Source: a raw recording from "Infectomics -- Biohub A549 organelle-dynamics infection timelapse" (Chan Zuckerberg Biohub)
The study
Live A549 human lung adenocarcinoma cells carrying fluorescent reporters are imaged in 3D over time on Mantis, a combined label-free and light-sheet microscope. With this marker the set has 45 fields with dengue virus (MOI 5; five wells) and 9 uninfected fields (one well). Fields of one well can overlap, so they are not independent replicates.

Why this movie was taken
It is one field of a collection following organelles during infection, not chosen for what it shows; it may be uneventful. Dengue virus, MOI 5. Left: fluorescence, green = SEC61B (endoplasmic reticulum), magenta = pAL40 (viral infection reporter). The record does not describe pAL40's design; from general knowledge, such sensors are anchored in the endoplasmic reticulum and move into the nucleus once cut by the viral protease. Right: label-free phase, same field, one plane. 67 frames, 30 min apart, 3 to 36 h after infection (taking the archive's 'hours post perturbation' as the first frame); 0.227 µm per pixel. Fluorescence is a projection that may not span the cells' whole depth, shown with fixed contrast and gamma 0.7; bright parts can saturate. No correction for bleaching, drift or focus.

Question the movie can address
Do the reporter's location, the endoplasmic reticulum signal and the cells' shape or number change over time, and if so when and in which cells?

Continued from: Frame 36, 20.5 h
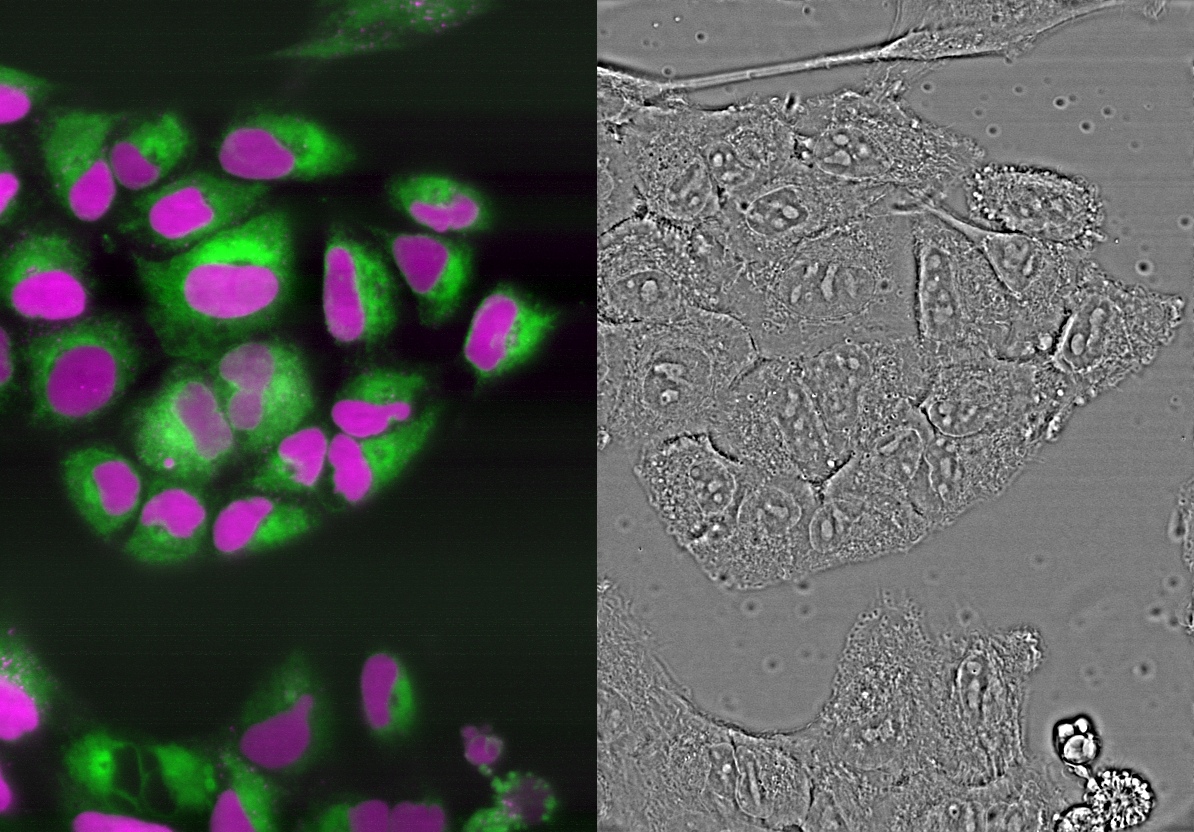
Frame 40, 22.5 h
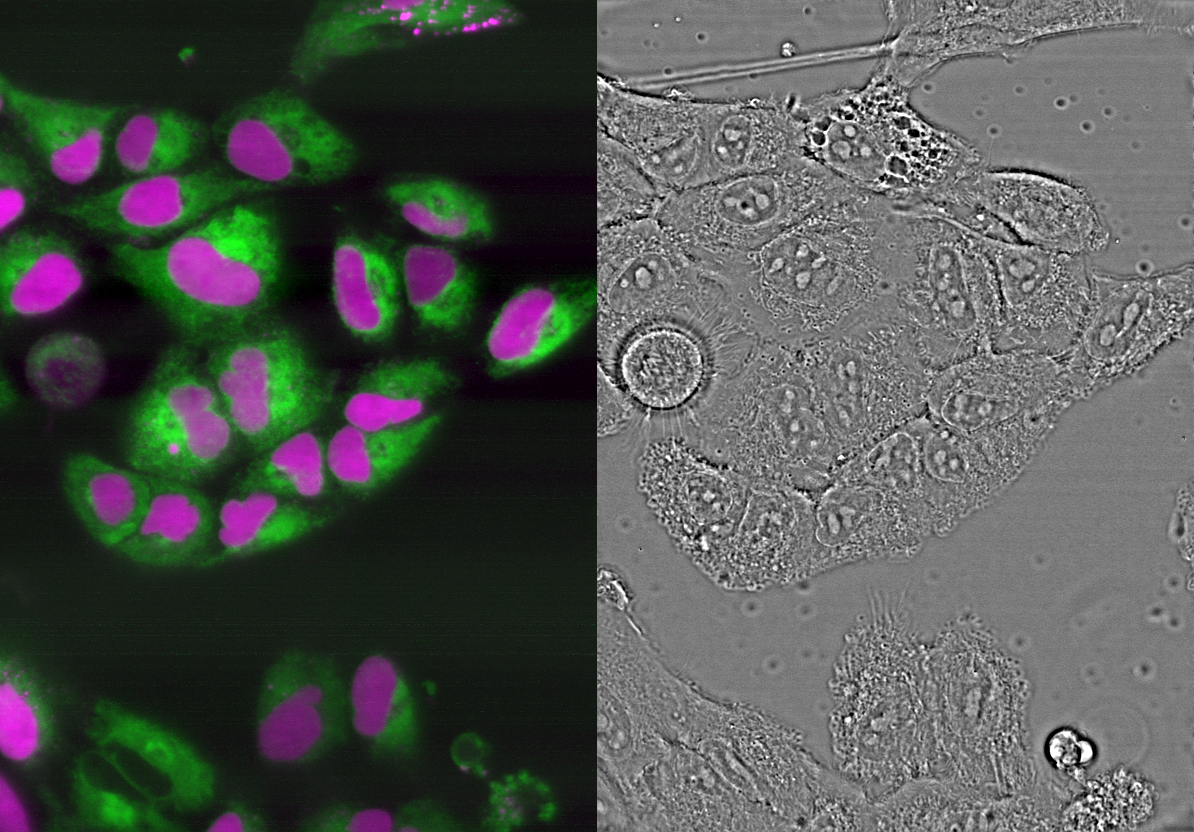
Probable protease activity still has not stopped mitosis: the left interior cell keeps a large, smooth, pAL40-filled nucleus through 22 h, then by 22.5 h is a sphere held by retraction fibres, its reporter dispersed. The unblebbed surface favours mitotic entry over death, although no daughters exist yet.

The island's upper-margin cell takes a different course. Vacuoles appear beside its nucleus at 22 h and crowd the cytoplasm by 22.5 h, leaving holes in SEC61B while the nucleus retains pAL40. Swollen endosomes or lysosomes are likelier than lipid droplets at this speed; viral stress is only a guess, since similarly loaded neighbours are unaffected.

In the upper central cell, the dense SEC61B patch disperses and the nucleus rounds out by 21.5 h, then both patch and indentation return at 22.5 h. Such reversibility favours mobile perinuclear ER over a fixed viral compartment.

The dead cell's detached body loses pAL40, consistent with membrane leakage. The lower central nuclei keep filling as their cytoplasm pales, reaching about five to seven times the cytoplasmic level by 22.5 h and the typical brightness of nuclei in this field. They have caught up within about three hours.

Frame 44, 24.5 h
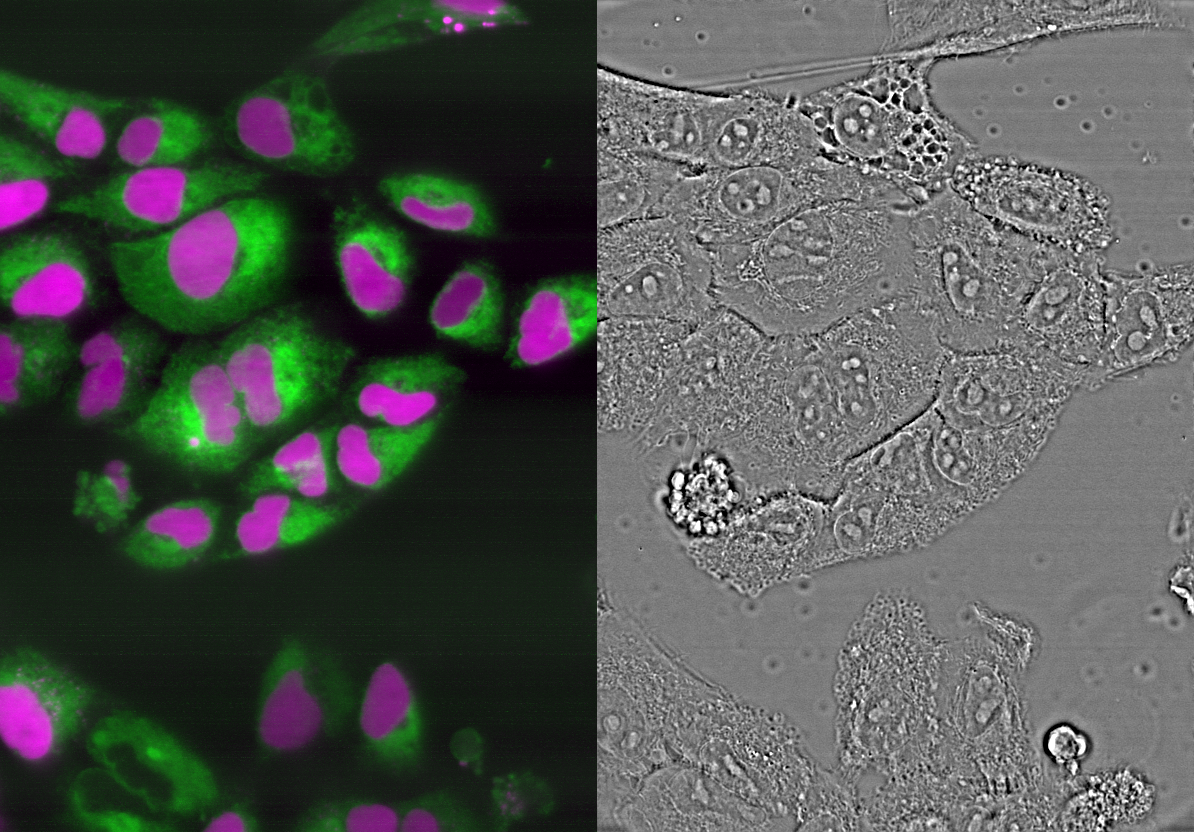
Death now reaches the main island while division continues beside it. The lower-left edge cell is spread with a whole, pAL40-loaded nucleus at 24 h, but by 24.5 h it is a shrunken, phase-bright cluster of blebs, its SEC61B broken up and pAL40 confined to a small body at one side. Collapse within half an hour again suggests apoptosis. Its nuclear reporter was no brighter than its surviving neighbours', so reporter level alone does not predict death, and viral causation remains unproven.

The rounded left interior cell produced two daughters by 23 h, both with nuclear pAL40, confirming mitosis. The vacuolated upper-margin cell keeps its vacuoles and an intact nucleus, so this swelling is not immediately lethal. The neighbour on its right is again studded with phase-bright granules or small blebs from 23.5 h. It carried the same fringe between about 18.5 and 22 h and smoothed out at 22.5 to 23 h, and uninfected cells often carry it too, so it is a passing surface state rather than a sign of dying.

In the upper central cell, the SEC61B patch compacts, then spreads by 24.5 h as the nucleus rounds out, further supporting mobile perinuclear ER.

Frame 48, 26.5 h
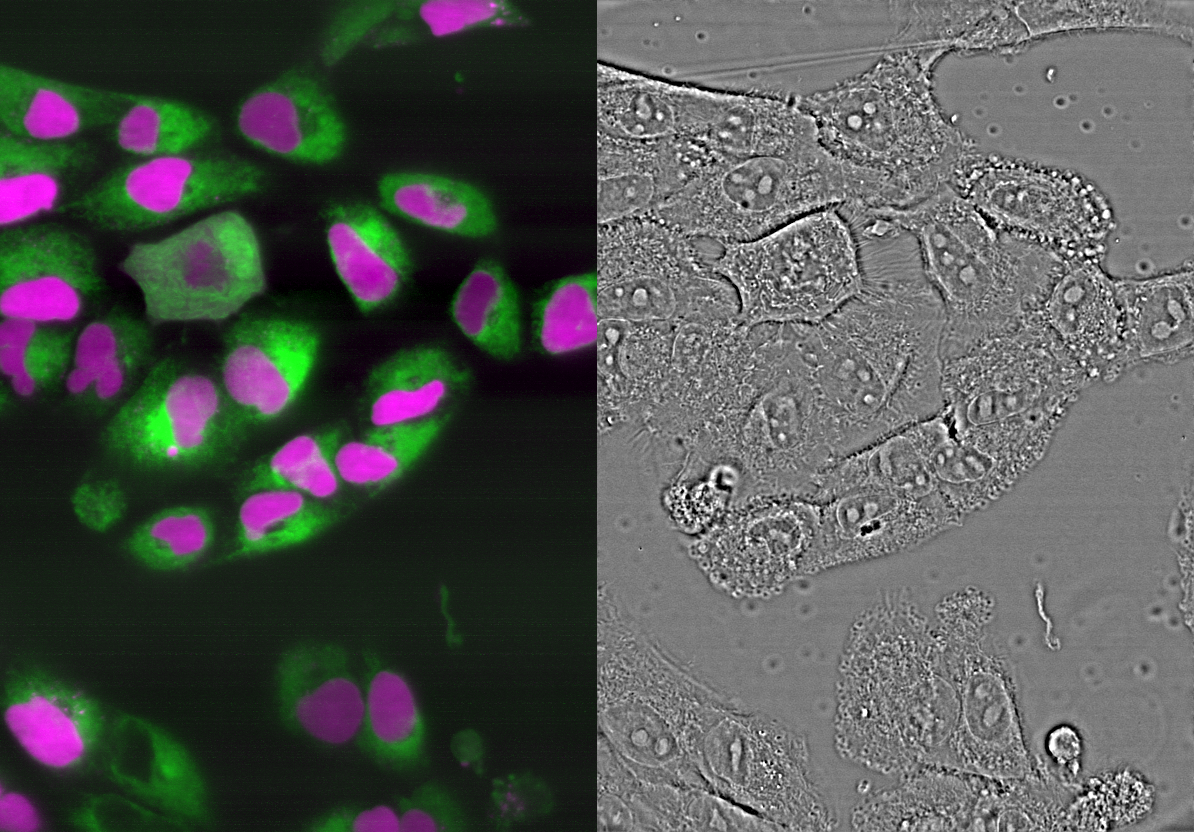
The upper central cell probably enters mitosis between 26 and 26.5 h, so high nuclear pAL40 still does not mean a blocked cell cycle. Its large, smooth nucleus is intact at 26 h; half an hour later the cell has contracted onto retraction fibres, nucleoli are gone in phase, and reporter has spread through the cytoplasm around a small SEC61B-poor centre, likely chromosomes. The cell is angular rather than spherical and no plate is visible, so envelope rupture during early death remains possible.

The upper-margin cell recovers from its vacuolation: vacuoles dwindle from 25 h and are largely gone by 26 h, and SEC61B refills the holes. Reversible endosomal or lysosomal swelling fits better than terminal damage. Its right neighbour stays studded with granules or blebs, yet keeps its nucleus.

The lower central daughters' nuclei move apart and round up, with SEC61B compacted on their outer sides. The dead lower-left cell loses its pAL40 body by 25.5 h, probably by leakage or detachment, while ER fragments linger.

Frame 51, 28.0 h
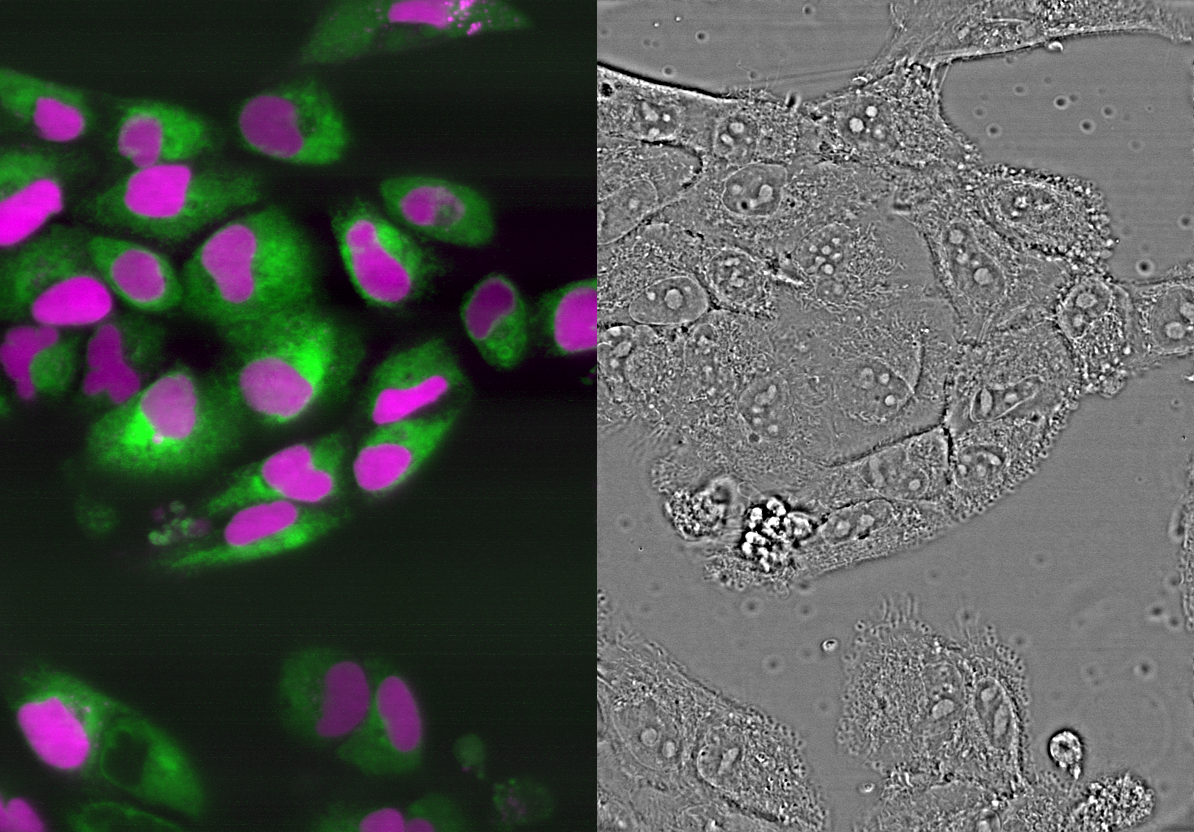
The upper central cell's contraction was mitosis, not envelope rupture: by 27 h it is two cells with blebs mainly along their outer margins, typical of cytokinesis, and by 27.5 h both have flattened around SEC61B-rimmed nuclei that have reconcentrated pAL40. The daughters are unequal, the inner-left one much smaller. Spindle displacement in a cell still pulled on by retraction fibres could explain that; a viral effect is only a guess.

Death continues nearby. The lowest edge cell is spread with a whole, pAL40-loaded nucleus at 27 h, then by 27.5 h is a cluster of phase-bright blebs, with SEC61B fragmented and pAL40 in one rounded body that has largely faded by 28 h. Apoptosis followed by membrane leakage fits best. It lay beside the earlier lower-left death, so local stress or a shared infection history is possible, but two cells cannot show spread.

The lower central daughters' nuclei stay loaded at about the field's typical level, beside dense SEC61B patches.

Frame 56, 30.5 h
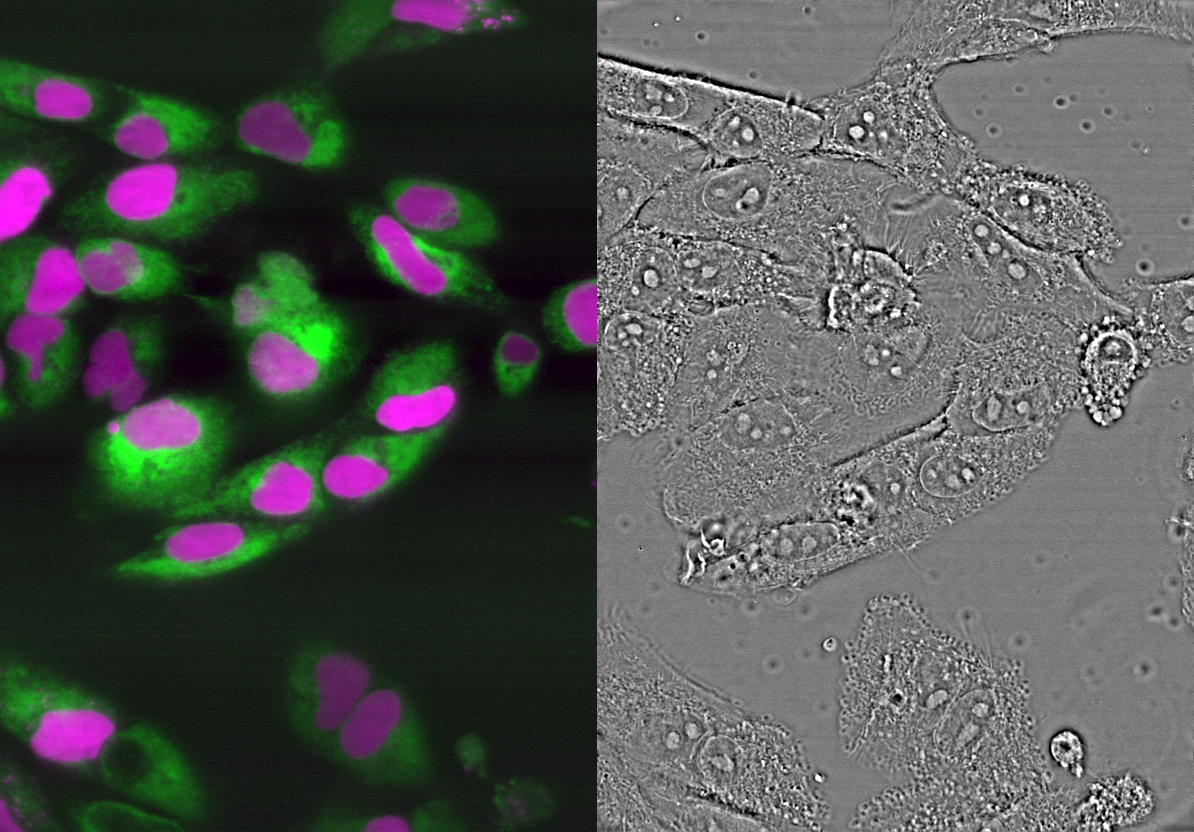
Death now takes a recently divided cell. The larger daughter of the upper central cell is spread with a lobed, pAL40-loaded nucleus at 30 h, but by 30.5 h it has collapsed onto retraction fibres as an irregular, blebbing mass. SEC61B fills its clumped lobes and only a weak pAL40 body remains at one side. Re-entry into mitosis about 3.5 h after division is very unlikely, so early apoptosis fits best. Its smaller sister survives, so shared ancestry did not fix their fate by this time.

The small right-flank cell declines differently: from 28.5 h it gradually rounds and shrinks, and phase shows blebs, yet its shrinking nucleus still holds pAL40. Detachment or slow death is possible.

Remains of the lowest edge cell lose visible fluorescence by 29 h and dwindle over living neighbours, perhaps through engulfment, while one neighbour advances into the vacated edge. The left lower central daughter keeps a pAL40 spot, now beside its nucleus, consistent with a micronucleus or an aggregate.

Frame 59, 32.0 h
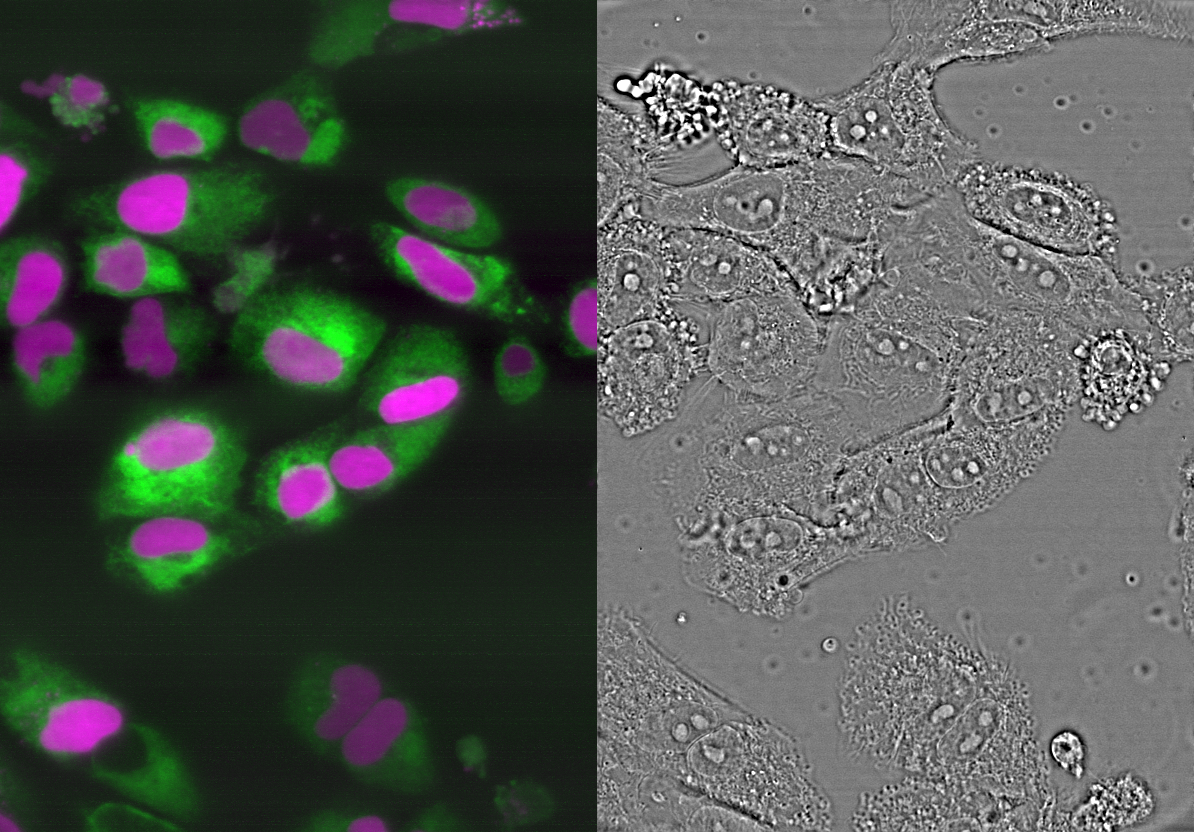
Another infected cell dies, again abruptly. The leftmost cell of the island's upper margin is stretched flat, with a smooth pAL40-loaded nucleus, at 31.5 h; by 32 h it is a phase-bright cluster of blebs with broken-up SEC61B and a shrunken pAL40 body, most consistent with apoptosis. Its right neighbour contracts at the same time, becoming compact and bleb-studded, although its nucleus still retains pAL40. Losing a partner that held the taut margin could cause this recoil, but early death is also possible.

The collapsed upper central daughter yields no daughters. It condenses to a smooth oval by 31.5 h, then loses shape as pAL40 and SEC61B fade, supporting death with membrane leakage over mitosis. The right lower central daughter spreads beside it, its dense ER patch loosening, perhaps as space becomes available.

The small right-flank cell blebs more heavily but keeps dim nuclear pAL40, so its decline remains slow. Most other reporter-positive cells retain intact nuclei and continuous ER.

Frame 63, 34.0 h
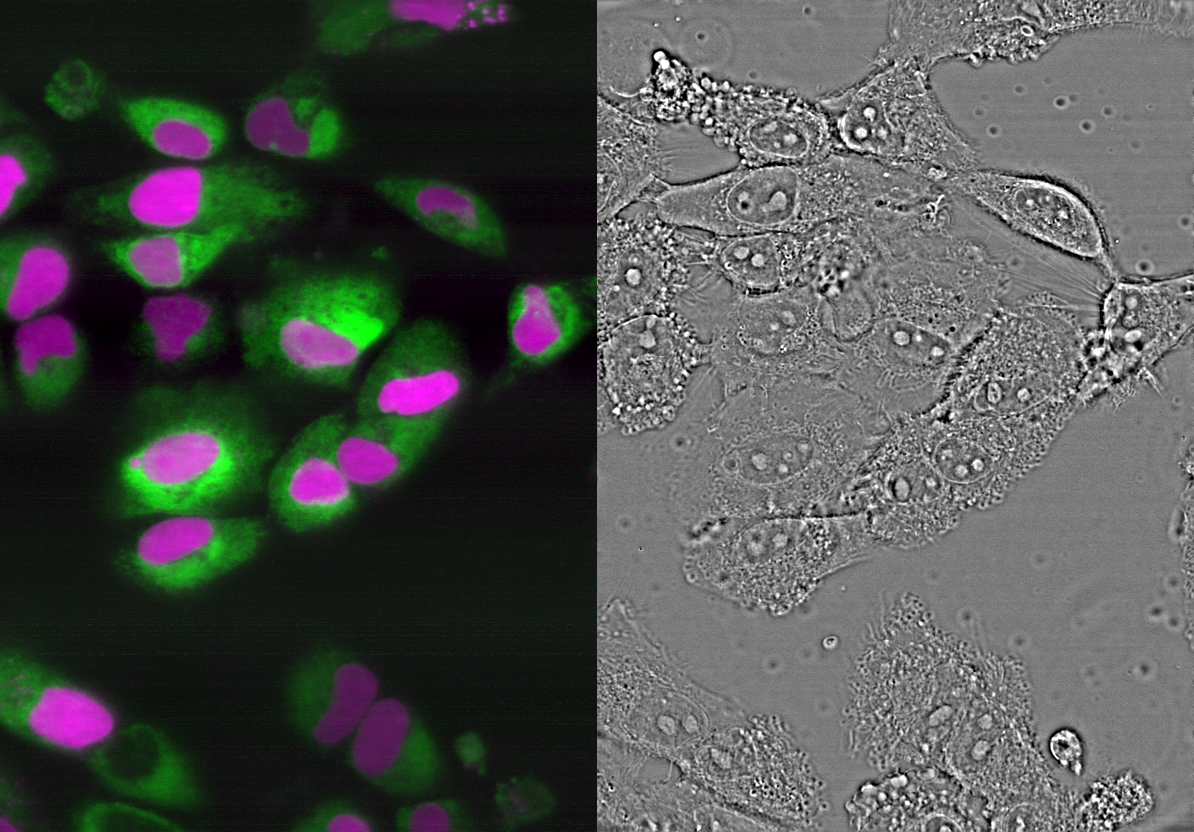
Slow death ends in the small right-flank cell: its SEC61B develops vacuole-like holes by 33 h, nuclear pAL40 nearly vanishes by 33.5 h, and only debris remains in phase. This gradual decline ending in leakage contrasts with the abrupt blebbing deaths, although both may be apoptosis seen at different tempos. The upper-margin corpse loses pAL40 by 33 h while SEC61B remnants persist and pale membrane blisters swell around it. Soluble reporter leaking before membrane-bound ER protein disperses fits secondary necrosis.

Neighbours remain motile. The SEC61B-rich, heavily pAL40-loaded right-flank cell slides outward after 33 h, contracts onto the debris and leaves retraction fibres; whether it engulfs any is unclear. The cell above it loses its marginal blebs and elongates, with SEC61B filling a nuclear indentation, so its blebbing was reversible. The dead upper-margin cell's right neighbour also keeps its pAL40-loaded nucleus, weakening the case for imminent death.

The right lower central daughter's ER patch compacts again, so its loosening was not lasting. No cell visibly divides.

